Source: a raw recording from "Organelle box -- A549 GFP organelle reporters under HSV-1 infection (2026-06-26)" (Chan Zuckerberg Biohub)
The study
Live A549 human lung adenocarcinoma cells, each well carrying one GFP-tagged organelle marker, are left uninfected or infected with mCherry-tagged herpes simplex virus 1 (HSV-1) at MOI 3 and imaged by spinning-disk confocal.

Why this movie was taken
It is one of 32 infected fields (wells B2, C2) filmed with this marker, beside 9 uninfected fields (well A2), to collect organelle reporter images over time; it was not chosen for what it shows. Four panels of one field: top left, GFP-tagged H2BC21, a chromatin marker (maximum projection, perhaps not the cells' whole depth); top right, label-free phase, one plane; bottom left, the virus's mCherry, which fills infected cells, one plane; bottom right, Hoechst (DNA), one plane. There are 7 frames, at 0, 3, 6, 9, 12, 15 and 18 h after virus was added; 0.352 µm per pixel. Cells can move, divide or detach unseen between frames. Fluorescence is shown with fixed contrast and gamma 0.7, and the brightest parts can saturate. Bleaching, drift and focus are not corrected. Fields of one well may overlap and are not independent replicates.

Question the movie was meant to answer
Do the chromatin marker, DNA stain, viral mCherry signal and cell shape change over 18 h after virus is added, and if so when and in which cells?

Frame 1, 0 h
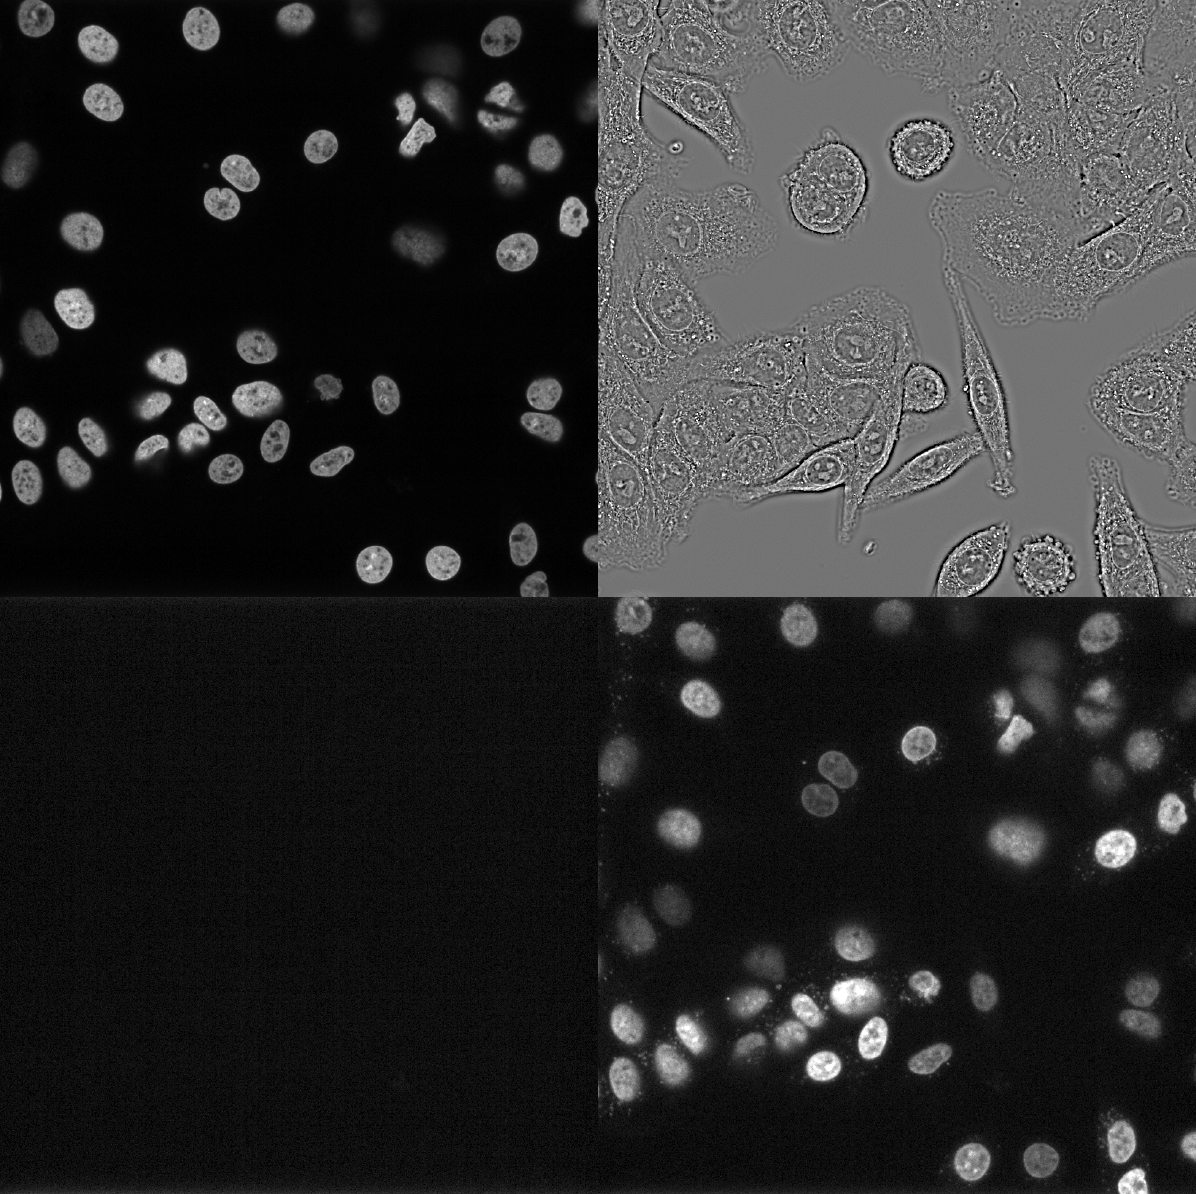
These A549 lung epithelial cells are at the starting line: virus has just been added, and no cell yet shows viral gene expression, since mCherry is at background in all of them. That does not mean no virus has bound or entered, because the reporter must first be transcribed and translated.

H2BC21 is a core histone packaged with DNA into nucleosomes, so its GFP reports where host chromatin lies, while Hoechst reports DNA directly. HSV-1 is known to deliver its genome through nuclear pores and replicate inside the nucleus, where its growing replication compartments push host chromatin toward the nuclear edge. The experiment asks whether that happens here, when, and in which cells. At MOI 3, random delivery would leave roughly 5% of cells without an infectious particle, and the others would receive differing doses.

For now, most nuclei are smooth ovals with finely mottled H2B, broken by dark gaps that match nucleoli in phase, and Hoechst largely agrees. Most cells are spread in flat islands, with some spindle-shaped. A few are already rounded, but those in the open areas keep interphase-like nuclei, so they are probably loosely attached rather than mitotic. One rounded cell beside the central island has a small, crumpled nucleus, dim for H2B but well stained by Hoechst; it may be dying, or simply have a folded nucleus that carries little tagged histone. Rounding and shrunken nuclei therefore cannot by themselves be blamed on virus later.

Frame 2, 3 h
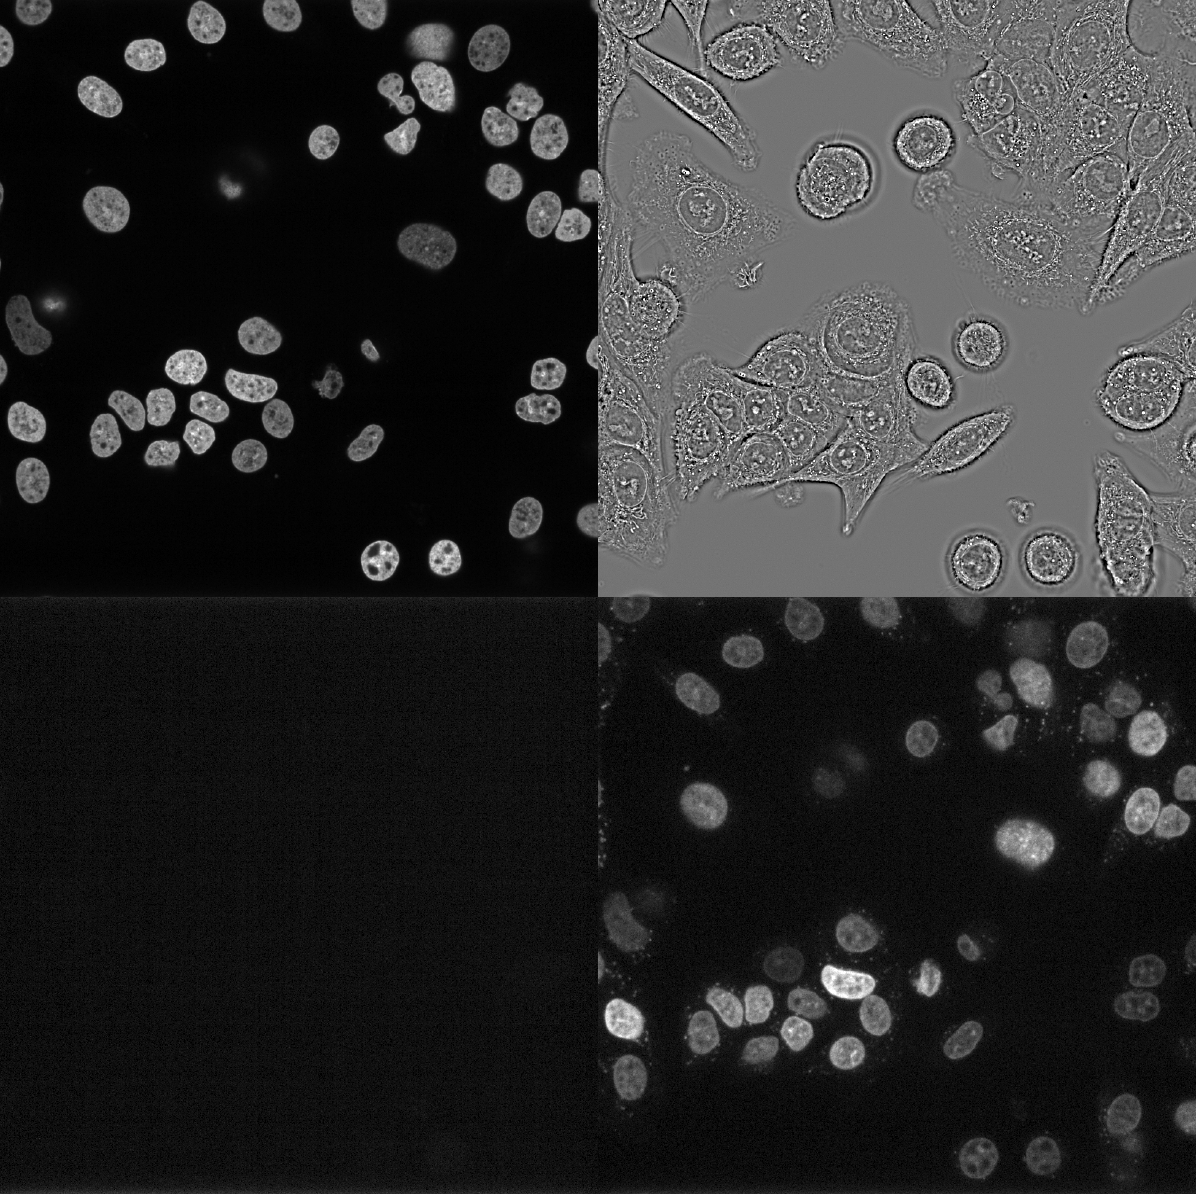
The viral reporter is just beginning to appear. mCherry remains at background in most cells, but it is faintly raised in one of the lower-edge pair and in one of two touching cells at the right, with their partners marginal. Elsewhere, any virus that has entered has not yet made detectable reporter protein. Some cells are meanwhile losing their grip. Both cells at the lower edge are now round, the right-hand pair has drawn in together, and a rounded cell with a small nucleus lies where a long spindle cell was, probably that same cell. Most island cells remain spread.

The nuclei of these same two pairs have changed: H2B now surrounds larger, sharper dark holes, with lower Hoechst there too, so chromatin is excluded from these spaces. They could be enlarged nucleoli, but their coincidence with the first mCherry favours early viral replication compartments, which in HSV-1-infected Vero cells begin to coalesce at about 4 h [PMC6832731].

In the large rounded body in the open area, the two nuclei have become a blurred H2B patch and faint Hoechst, probably because they lifted out of focus, though condensation is possible. The crumpled nucleus beside the central island persists without visible reporter.

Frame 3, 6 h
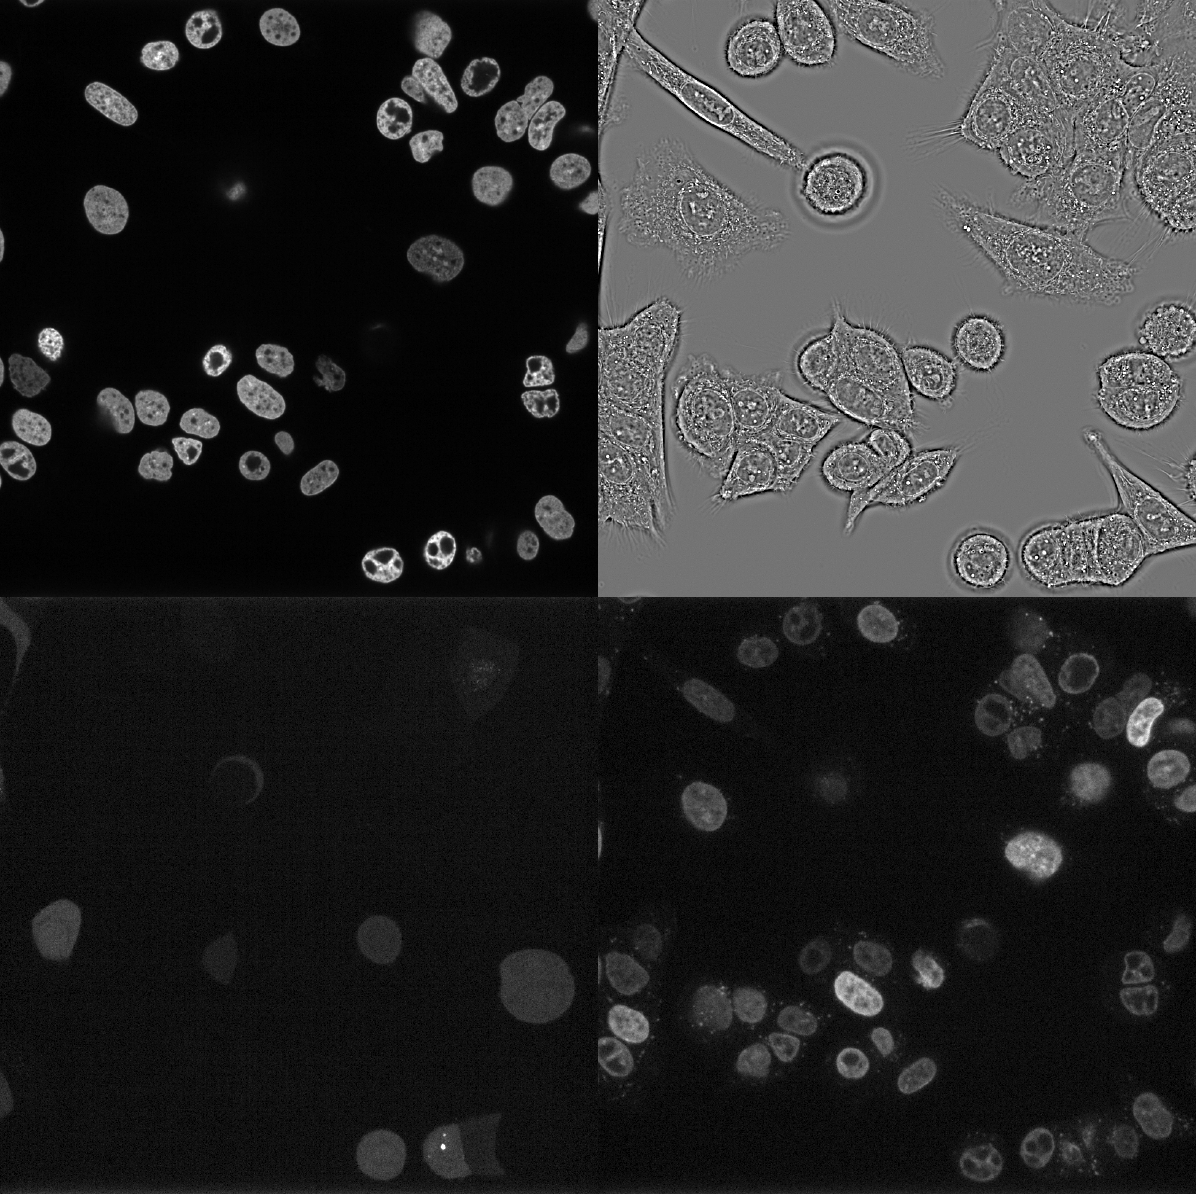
Viral gene expression is now unmistakable in a subset of cells, and host chromatin is being displaced in their nuclei. mCherry has climbed well above background in the lower-edge pair, the right-hand pair and the rounded cell I took to be the former spindle, so several early rounders were probably already infected. A left-edge cell has lit up too. In the two pairs, the 3 h holes have enlarged and merged, leaving H2B as bright rims and struts, with Hoechst matching. This strengthens the replication-compartment reading over enlarged nucleoli, although no viral DNA or protein marks the holes. Bright mCherry puncta already lie over one lower-edge nucleus, and fine ones over a hollow upper-right nucleus.

Similar hollow nuclei have appeared in the central island and upper right. Some have faint mCherry and others none clearly detectable, so in these cells chromatin exclusion may become visible before the reporter does. The rounded two-nucleus body in the open area shows mCherry mainly as a thin crescent along one side, probably part of one of two apposed cells.

Both large, flat cells in the open area remain mCherry-negative with evenly mottled nuclei, consistent with later or no infection. The crumpled nucleus also remains negative and has kept its form for 6 h, which argues against rapid death.

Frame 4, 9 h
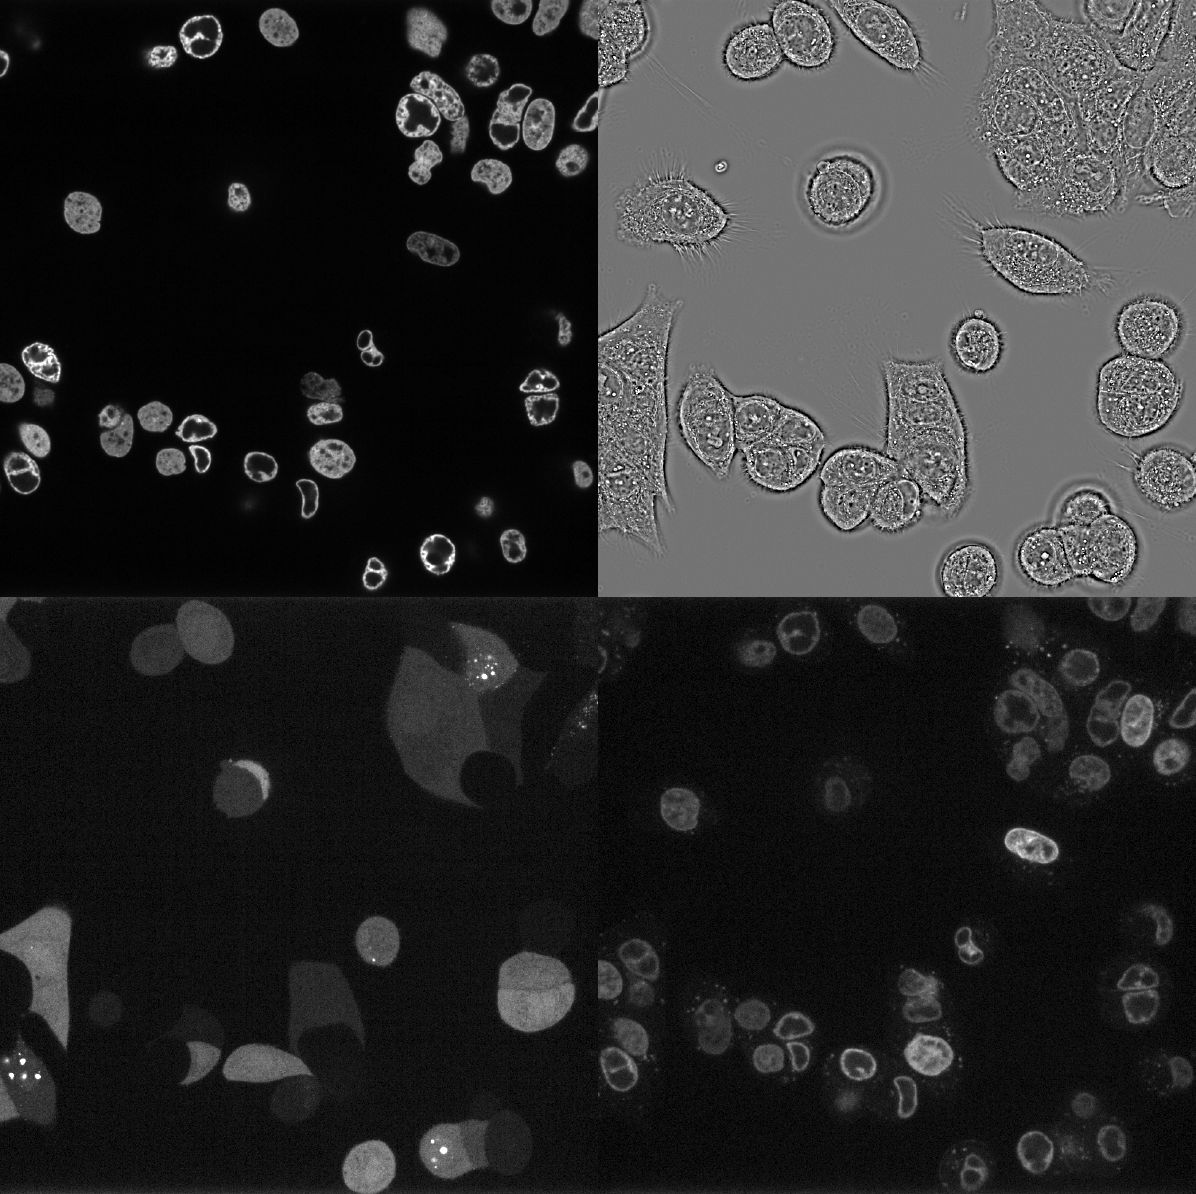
Infection has moved from scattered cells into much of the population, and chromatin displacement often comes before clear reporter. One hollow central-island nucleus lacked clear mCherry at 6 h and the hollow upper-edge nucleus had only a trace; both cells now carry it. In them, and in one lower-edge cell, H2B is thinned to a rim around large cavities, with Hoechst similarly low inside, so DNA and histone are displaced together, probably by expanding, fusing replication compartments. Cells starting later, or with less virus, probably explain the mottled, mCherry-negative nuclei beside them.

mCherry gathers in bright puncta over nuclei in at least four cells, at the left edge, lower edge and upper right; these could be reporter accumulations or viral assembly sites, which I cannot separate here.

Cell shape follows less strictly. Central-island cells have drawn together and partly rounded, while upper-right cells stay flat despite mCherry. Both open-area cells are retracting, trailing fine fibres, and remain mCherry-negative, but their nuclei now differ. The right-hand one has cavities in both H2B and Hoechst, so it is probably already infected; the left one is still evenly mottled. The rounded body in the open area shows a bright cap against a dimmer round body, with a sharp step between them, as expected of two separate cytoplasms.

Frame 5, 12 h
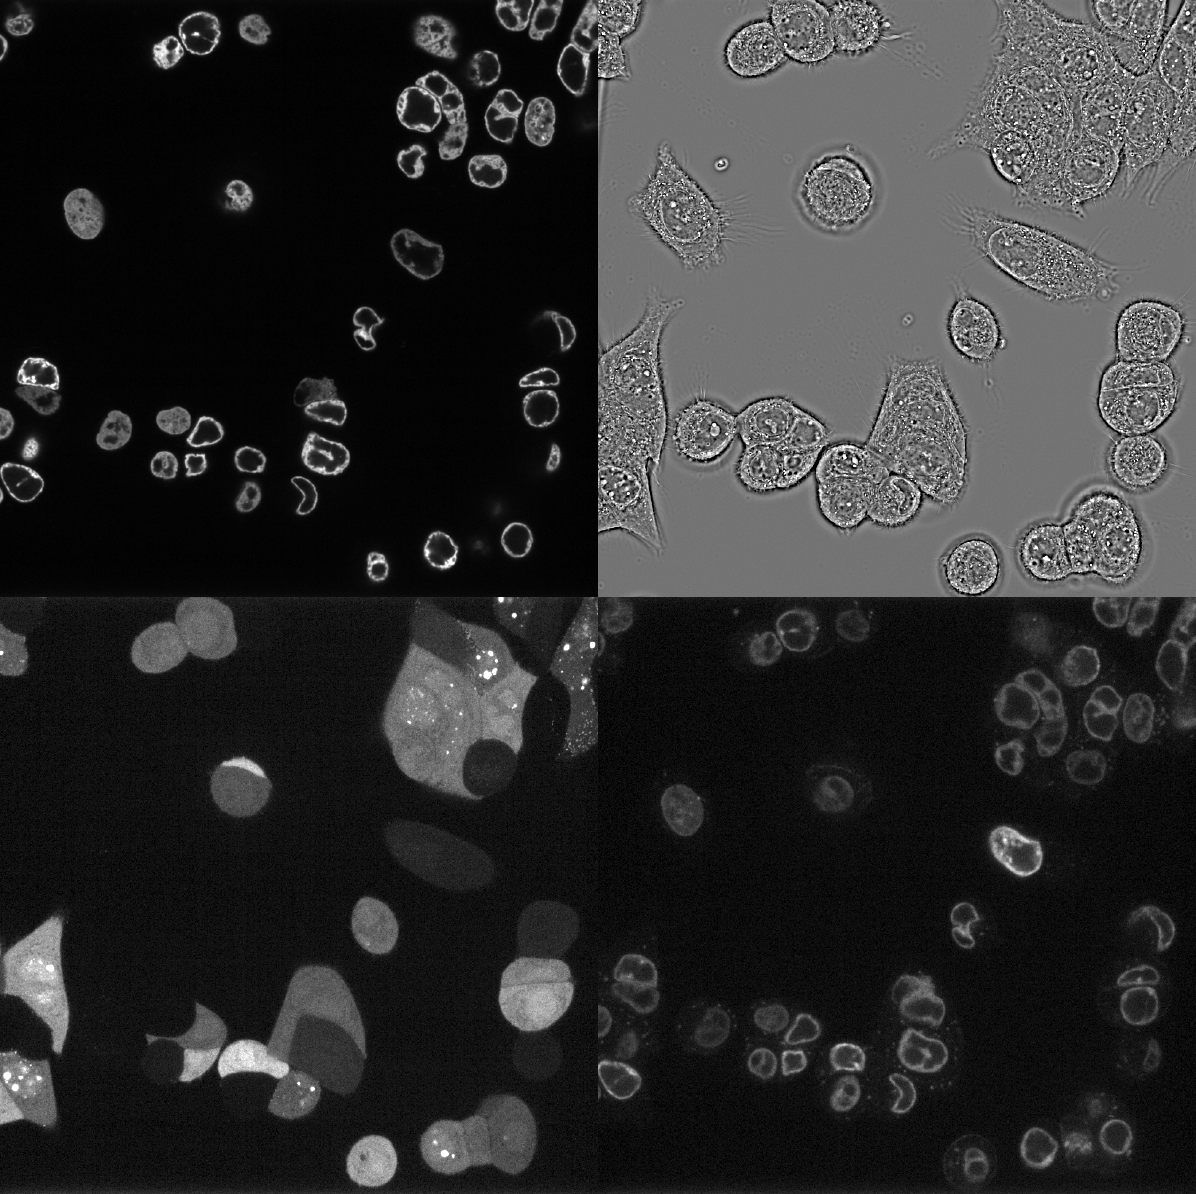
Infection is now catching cells that started late, and some go from mottled to hollow within one 3 h interval. The right-hand open-area cell confirms its infection: its nucleus, which had shrunk as the cell retracted, has regained its earlier size, the cavities have fused so that H2B and Hoechst lie at the rim, and faint mCherry has appeared. A large mottled nucleus in the central island has opened in one step, and one in the cluster to its left is opening with the first faint reporter. In the lower-edge cluster, a nucleus that was already partly open has cleared to a thin rim. Expanding replication compartments are the probable cause in each.

Displacement still outruns the reporter: a rounded upper-right cell has a hollow nucleus but only faint mCherry. The central-island cell with the crescent nucleus, nearly dark at 9 h, is now positive. mCherry has strengthened and gained puncta in several cells, including the flat upper-right and left-edge ones, consistent with later-stage expression. The crumpled nucleus now lies within a clearly positive, spread area of the central island, so it no longer stands apart from infection.

Shape remains a poor guide. A cell left of the central island has rounded with no clear mCherry and a mottled nucleus, and the left open-area cell stays negative and mottled, so infection there is unproven.

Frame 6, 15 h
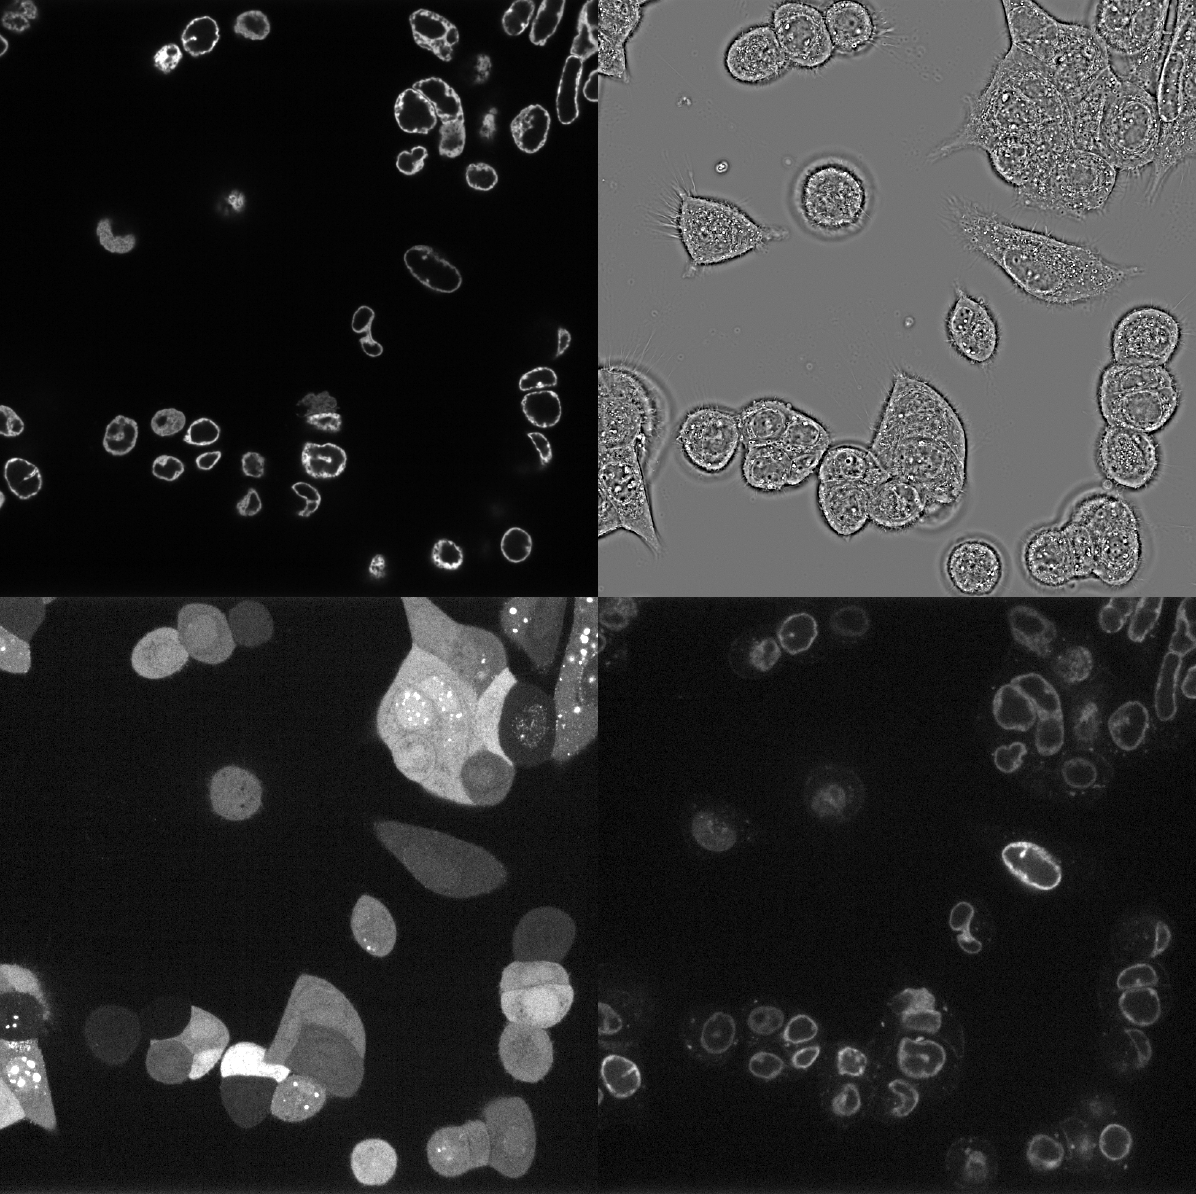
Most of the remaining late cells are now visibly infected. The rounded cell left of the central island, without clear mCherry and mottled at 12 h, now has faint mCherry and a clear H2B rim around a residual inner body, so its rounding may have been an early effect of infection after all. In the adjoining cluster, a nucleus that had begun to open has hollowed further as its mCherry rose several-fold, and the lowest cell of the right-hand column has brightened strongly.

The two signs can also advance together: the third cell of the upper-edge trio, with only a trace of mCherry at 12 h, is now plainly positive, and its H2B and Hoechst have both withdrawn from the nuclear centre, leaving a thick rim. An upper-right nucleus has opened and carries fine mCherry puncta despite dim cytoplasm, suggesting a nuclear accumulation. Two hollow nuclei nearby have become small, faint H2B patches, either collapsing or leaving focus.

The right-hand open-area nucleus keeps its thin rim as mCherry rises. The left open-area cell has become more polarised and its H2B crescent-shaped, while Hoechst in its single plane still fills a fuller oval; the nucleus is probably indented or tilted. Without a hollow rim or mCherry, its infection remains unproven.

